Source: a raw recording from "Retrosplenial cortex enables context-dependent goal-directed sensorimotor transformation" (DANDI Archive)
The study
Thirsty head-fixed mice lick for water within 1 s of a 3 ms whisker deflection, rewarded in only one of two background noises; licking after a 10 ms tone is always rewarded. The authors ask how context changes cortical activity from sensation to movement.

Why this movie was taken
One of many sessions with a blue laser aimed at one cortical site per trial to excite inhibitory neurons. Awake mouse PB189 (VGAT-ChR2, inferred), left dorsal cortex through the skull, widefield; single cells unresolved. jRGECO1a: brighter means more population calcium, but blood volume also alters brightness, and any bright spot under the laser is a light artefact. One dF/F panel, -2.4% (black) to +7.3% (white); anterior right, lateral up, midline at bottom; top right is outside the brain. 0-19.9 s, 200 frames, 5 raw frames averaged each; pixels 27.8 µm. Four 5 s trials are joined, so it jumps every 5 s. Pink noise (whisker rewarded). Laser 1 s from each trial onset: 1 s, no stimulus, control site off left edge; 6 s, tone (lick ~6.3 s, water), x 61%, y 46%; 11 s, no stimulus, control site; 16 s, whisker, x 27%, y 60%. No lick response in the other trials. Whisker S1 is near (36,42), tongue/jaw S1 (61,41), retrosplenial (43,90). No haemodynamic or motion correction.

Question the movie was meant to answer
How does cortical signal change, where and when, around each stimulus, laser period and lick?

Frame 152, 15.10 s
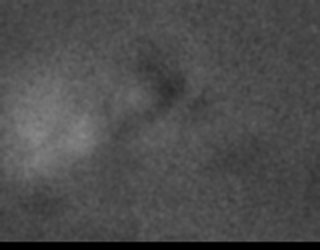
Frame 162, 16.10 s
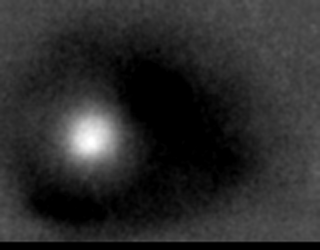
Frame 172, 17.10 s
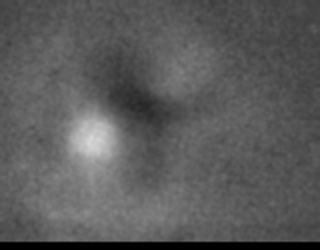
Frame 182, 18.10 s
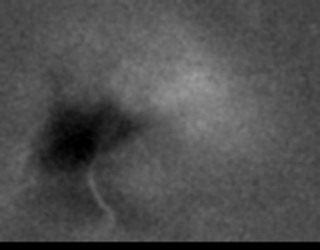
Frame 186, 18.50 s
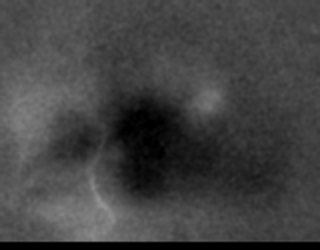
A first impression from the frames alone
An arc-shaped sensorimotor off-state is present just before the whisker deflection that the mouse misses. Frames: at 15.9 s, before light or stimulus, a sharply bounded arc is low while posterior and retrosplenial cortex are not. Notes report the same parts falling together at 15.4 s and recovering by 15.6 s. Established: whisker S1 and frontal whisker motor cortex are strongly connected. Inference: a whole sensorimotor loop may enter a shared off-state, and a deflection arriving in it may fail to evoke a response or a lick, irrespective of laser. The laser on this trial prevents a causal reading.

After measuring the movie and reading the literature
Dark arc does not explain the missed tap
A brief, real dip in signal along the whisker-to-mouth part of the cortex preceded one unanswered whisker tap, but in five films the same region was also low before three of five answered taps, so nothing here shows that the dip made the mouse miss.

The test that would settle this cannot be run here: there are ten whisker deflections in calcium mice, only two without laser, and no unlit miss. What follows can refute a rule, not exclude a weak bias.

Just before the fourth trial's deflection a curved strip of cortex does go dark. At 15.9 s one connected 9 mm2 region is below -0.8% while retrosplenial cortex is at +1.4%. The main light rise comes at 16.1 s, the corner outside the brain is steady, and the tdTomato movie has much smaller steps. A fast fall in population calcium is the likely source, but this is inferred: neither motion nor blood was corrected. Subtracting each pixel's 25th percentile could alter relative depths, but that offset is constant and cannot make a dip appear within 0.1 s. Averaging five raw frames blurs its timing; the trial join is 0.9 s earlier. Choosing this frame from an excerpt does make it look special.

The arc runs from barrel cortex through tongue/jaw sensory and motor cortex to the edge of anterolateral motor cortex and spares the whisker motor point, so it is not the proposed whisker loop.

Low signal there does not mark misses. It preceded 5 of 10 deflections, and 3 of those 5 drew licks. Two were laser-free hits in the same mouse and rule, although those were broad lows rather than arcs (r 0.16 and 0.08). The arc-like one, in PB187 (r 0.51, z -1.97), was licked 0.4 s later despite a laser. On arc-specific contrast the present trial is the most extreme (z -3.08), and only 2 of 10 deflections qualify, one licked and one not. Mean level was no lower before no-licks (P 0.73).

Two results went against my first reading. Low level came before 7 of 19 trial onsets, more than the 2.8 expected, so the quiet window may favour it; and frame-160-like patterns in other movies are no commoner than matches to random frames.

Whether the deflection excited barrel cortex cannot be judged, because light glow reaches it. A laser 1.1 mm from the whisker S1 point is a sufficient, untested, cause of the miss; the authors report that inhibiting whisker S1 lowers licking and depresses cortex widely.

The paper analyses pre-stimulus correlations by outcome and subtracts the pre-stimulus level. Nearest elsewhere, fast pre-stimulus fluctuations are established and did not change choice in a visual task (PMC6510533); mean fluorescence was slightly lower before responses (PMC7758730). What remains is one arc's shape, with no demonstrated function.

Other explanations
(a) Shared off-state makes the deflection fail irrespective of laser: about 5%. For: timing, and this is the most arc-specific low before any of the 10 deflections (z -3.08). Against: 3 of 5 licked deflections also followed low level, including one arc-like; whisker M1/M2 spared. Failure to evoke cannot be measured: wS1 rose about 2%, and the light glow at that distance is about +0.5 to +1.6%.
(b) Withholding/quiet-window low in orofacial cortex, a specific form of the main explanation: about 35%, not exclusive of it. For: 7 of 19 onsets low against 2.8 expected; mean pre-onset z -0.54 (P 0.007, same caveats). No face video to test it.
(c) Slow 2-6 Hz disengaged rhythm: about 10%; two dips 0.5 s apart are only suggestive, power not testable on this excerpt.
(d) Haemodynamics of the fast edge: <5%; tdTomato steps much smaller, but one control movie in one other mouse.
(e) Early laser or trial-start light: <3%; no spot rise before 16.0 s.
(f) Motion, splice, display: <5%; splice at 15.0 s is 0.9 s away, outside-brain corner steady, no clipping; no valid motion test.

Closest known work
Nearest: PMC6510533 (opened by passages). Widefield voltage/calcium in mice: fast pre-stimulus fluctuations span many areas without obvious movement, account for evoked variability, and do NOT alter choice. Differs: visual task, bilateral imaging. What is left as new: only the particular arc shape in one trial, untested for function.
PMC7758730 (opened by passages): misses follow more 3-6 Hz power, strongest in somatomotor cortex near barrel cortex; mean fluorescence slightly LOWER before choices. Differs: visual/auditory tasks; power, not one dip.
PMC8285666 (opened by passages): whisker-evoked reduction in tjS1/tjM1 suppresses early licks. Same areas, but after the stimulus.
PMC13313688 (source, opened): pre-stimulus correlations by outcome.
PMC4850419, PMC8788860, PMC7901152, PMC8489558, PMC4686423: abstracts seen only.

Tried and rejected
- Motion by phase correlation: failed (nonsensical shifts), not used.
- Angular test of the wS1 rise first used the nominal laser centre and gave a false asymmetry; about the measured glow centroid most vanished. Evoked response is unmeasurable.
- Permutation of arc level against licking: no support, n=10; repeated with robust z, 0.3 s mean, arc minus rest, and pattern r: no support.
- Template recurrence: not above random templates, so withdrawn as evidence of a distinctive recurring arc.
- 'Chance timing': weakened by 7 of 19 low onsets and dropped from the explanation.
- Early light: rejected from spot trace. Haemodynamics: unlikely.
- A recalled paper on low-amplitude states and hits was not found and is not used.

